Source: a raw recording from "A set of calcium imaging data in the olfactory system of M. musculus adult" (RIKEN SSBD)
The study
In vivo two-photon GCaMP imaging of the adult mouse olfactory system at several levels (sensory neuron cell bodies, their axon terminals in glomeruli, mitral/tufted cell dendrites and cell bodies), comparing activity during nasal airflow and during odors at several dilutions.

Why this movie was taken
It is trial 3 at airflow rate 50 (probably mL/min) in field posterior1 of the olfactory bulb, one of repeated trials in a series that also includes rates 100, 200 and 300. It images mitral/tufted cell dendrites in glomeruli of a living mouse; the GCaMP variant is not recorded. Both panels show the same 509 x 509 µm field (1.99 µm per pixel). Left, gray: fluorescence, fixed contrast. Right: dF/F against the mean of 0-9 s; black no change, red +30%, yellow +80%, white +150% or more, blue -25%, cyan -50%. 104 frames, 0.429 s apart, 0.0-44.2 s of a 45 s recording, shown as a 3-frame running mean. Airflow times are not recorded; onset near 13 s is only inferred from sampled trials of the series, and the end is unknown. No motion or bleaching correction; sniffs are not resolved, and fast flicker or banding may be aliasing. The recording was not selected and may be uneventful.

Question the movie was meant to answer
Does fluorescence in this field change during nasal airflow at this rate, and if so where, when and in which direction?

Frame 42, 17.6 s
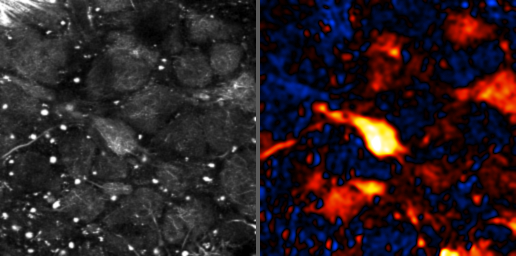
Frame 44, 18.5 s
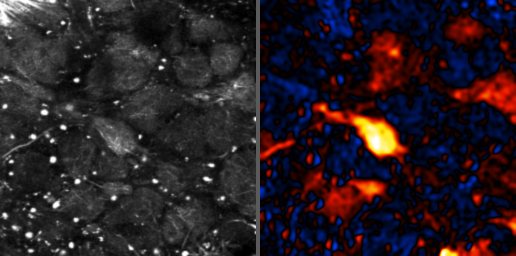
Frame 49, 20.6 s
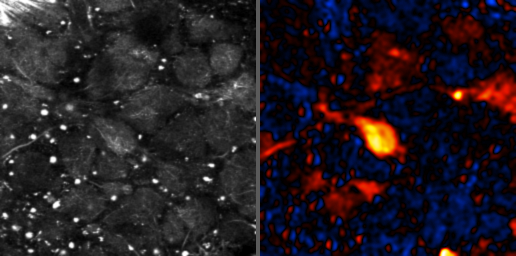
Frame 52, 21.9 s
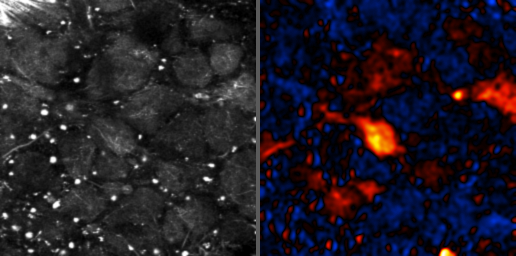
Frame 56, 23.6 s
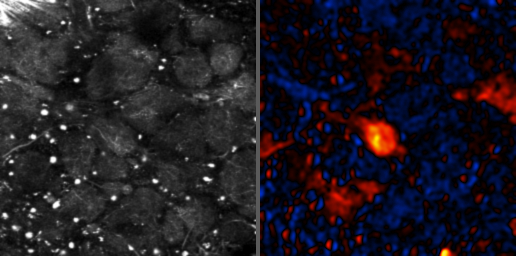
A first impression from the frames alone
A compact structure fires late in the response and again 13-15 s later, each time after its neighbouring tuft. Frames show the spot climbing while the adjoining tuft sits on a flat plateau. It peaks near 20.2 s and fades by 24.5 s. The notes do not report that a small positive spot returns at the same place at 33.5-35.2 s. The tuft and strand are weakly raised at 32.6-33.9 s, and by 35.2 s the tuft is quiet while the spot remains. The same order, tuft first and spot later, therefore occurs twice. Inference: this is one cell body or proximal dendrite (external tufted, superficial tufted or another labelled cell) that integrates glomerular input slowly or fires delayed bursts. The earlier summary says the first event recurs in other trials at this rate, which argues against chance. A brief focus change remains possible for the second, weaker event.

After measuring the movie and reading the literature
One spot lights up late, then again
In a living mouse's smell centre, one cell-sized spot brightens seconds after airflow starts and again 10-15 seconds later, in all six recordings checked (one repeat was weak), and its second flash does not follow a flash in the neighbouring tuft; the cause is not known.

Two points come first. The proposed order, tuft then spot, fails across trials for the second event. And neither the cell's identity nor the cause can be tested with these movies.

What is seen is one structure, about 8 x 10 um, beside the bright tuft at the right edge. It brightens with its surroundings at airflow onset, then again by itself. In the main movie it peaks at 21.0 s at +196% while the tuft is at about a third above baseline, and returns at 34.7 s at +41%, 9 SD. Both late events appear in six of six trials: first at 20.2-21.4 s in four rate 50 trials and one rate 100 trial, at 26.6 s in one rate 200 trial; then at 33.0-36.9 s. One second event is weak (4.7 SD), and at rate 100 the first merges with a bright neighbour. Second-event times cluster more than a uniform spread would (p about 0.01).

Image shift at the second event is below 0.1 pixel and neighbours keep their brightness. The three-frame running mean broadens events to at least 1.3 s, so the rise time says little. It cannot create an isolated event or one seconds away from the tuft's. Display as dF/F cannot either, since the grey panel shows it. The display offset was not subtracted, so percentages are approximate.

The second event does not copy the tuft. In the six-trial mean the spot rises 94% while tuft and adjoining structures stay nearly flat. Tuft bumps of 4-13% occur without the spot and at no fixed lag. A thin thread leading left, away from the tuft, co-varies weakly with the spot, so the tuft may not be its parent.

The best reading, inferred, is a single labelled cell or dendrite with its own delayed and recurring activity. Several simple mechanisms came out against. It is not a pure OFF response: five of six first events begin before the tuft falls at about 24 s. It does not simply await weaker drive: at rate 100 it fires with the tuft at half its peak, on a plateau like that at rate 200. The interval is not fixed (10.3-15.4 s). Late change is not unique to this spot: a nearby glomerular edge also changes, though as a lasting elevation. Glia and unrecorded breathing remain possible.

The nearest paper opened, PMC3578271, reports OFF responses of juxtaglomerular cells to odor; delayed responses are also known (PMC4219419). Left as new is the second, odorless event, in one structure of one mouse. The likely source paper could not be read. Needed: z-stack, breathing trace, varied airflow duration, all repeats at rates 100-300.

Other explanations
(1) Slow integration of input from the right-edge tuft, or a fixed tuft-to-spot sequence: about 12%. For: tuft bumps precede the second event in the main movie and within 9 s in all six. Against: no fixed lag, larger bumps without events, lagged correlations scattered from -5 to +5 s, no earlier firing in the rate 200 trial.
(2) Glial calcium: about 12%. For: delay of seconds, symmetric time course, driver unrecorded; PMC3578271 cites astrocyte responses to 10 s odors. Against: the record says M/T dendrites; +41 to +236% is above that paper's 15% cutoff, though that cutoff was for other dyes and 2 s odors.
(3) Unrecorded breathing or arousal: about 5%. For: second events cluster near 35 s. Against: field mean -0.4 to +1.1% at the event. It could still act on this cell alone.
(4) Motion, focus or display artefact: about 1%.
Common late activity: other sites also change late. A glomerulus-edge site (80,192) passes a transient detector in 6 of 6 trials and this spot in 5 of 6, so late change is not unique to the spot; but that site stays raised from 28 s on and correlates with the spot at -0.41 to +0.38.

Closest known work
Nearest, opened: PMC3578271 (passages): juxtaglomerular neurons with OFF calcium responses whose latency follows stimulus duration. Same: single cells near glomeruli, reproducible, late. Different: odor; here 5 of 6 first events precede airflow end (inferred from tuft fall), and a second event follows. Left as new: the second event 10-15 s after the first, without odor.
PMC4219419 (opened): mitral cells and glomerular interneurons have slow or delayed responses, mitral cells occasional off-responses; none in almost 1000 external tufted cell-odor pairs. No repeat event in passages read.
PMC4254087 (opened): spontaneous mitral bursts of about 122 s separated by about 129 s; much slower, not stimulus-locked.
PMC6597857 (opened): sister tufted cells differ in latency by tens of ms; here seconds.
PMC6397952 (opened): M/T cells sensitive to odor decrements.
PMC8059884 (opened): slow and prolonged glutamate input to M/T cells; cites mitral rebound discharge (Balu and Strowbridge 2007, not opened).
PMC13116878 (opened): airflow-driven glomeruli.
PMC3610170 (opened): sniff bursts can give apparent offset responses; no sniff trace here.

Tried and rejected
Motion/focus artefact. Chance placement. Fixed tuft-to-spot lag. Field-wide event. Pure OFF response (5 of 6 first events start at 17.6-18.4 s, before tuft fall at 23.6-24.0 s). Fixed 7-8 s timer (fails in the one rate 200 trial). Burst as drive wanes (fails at rate 100). Fixed-interval echo (intervals 10.3-15.4 s). Slow rise as evidence of integration: rises of 1.3-2.1 s are close to the 1.3 s running mean and to tuft onset (0.9-1.3 s), so uninformative. Uniqueness of late change to this spot (another site also passes).

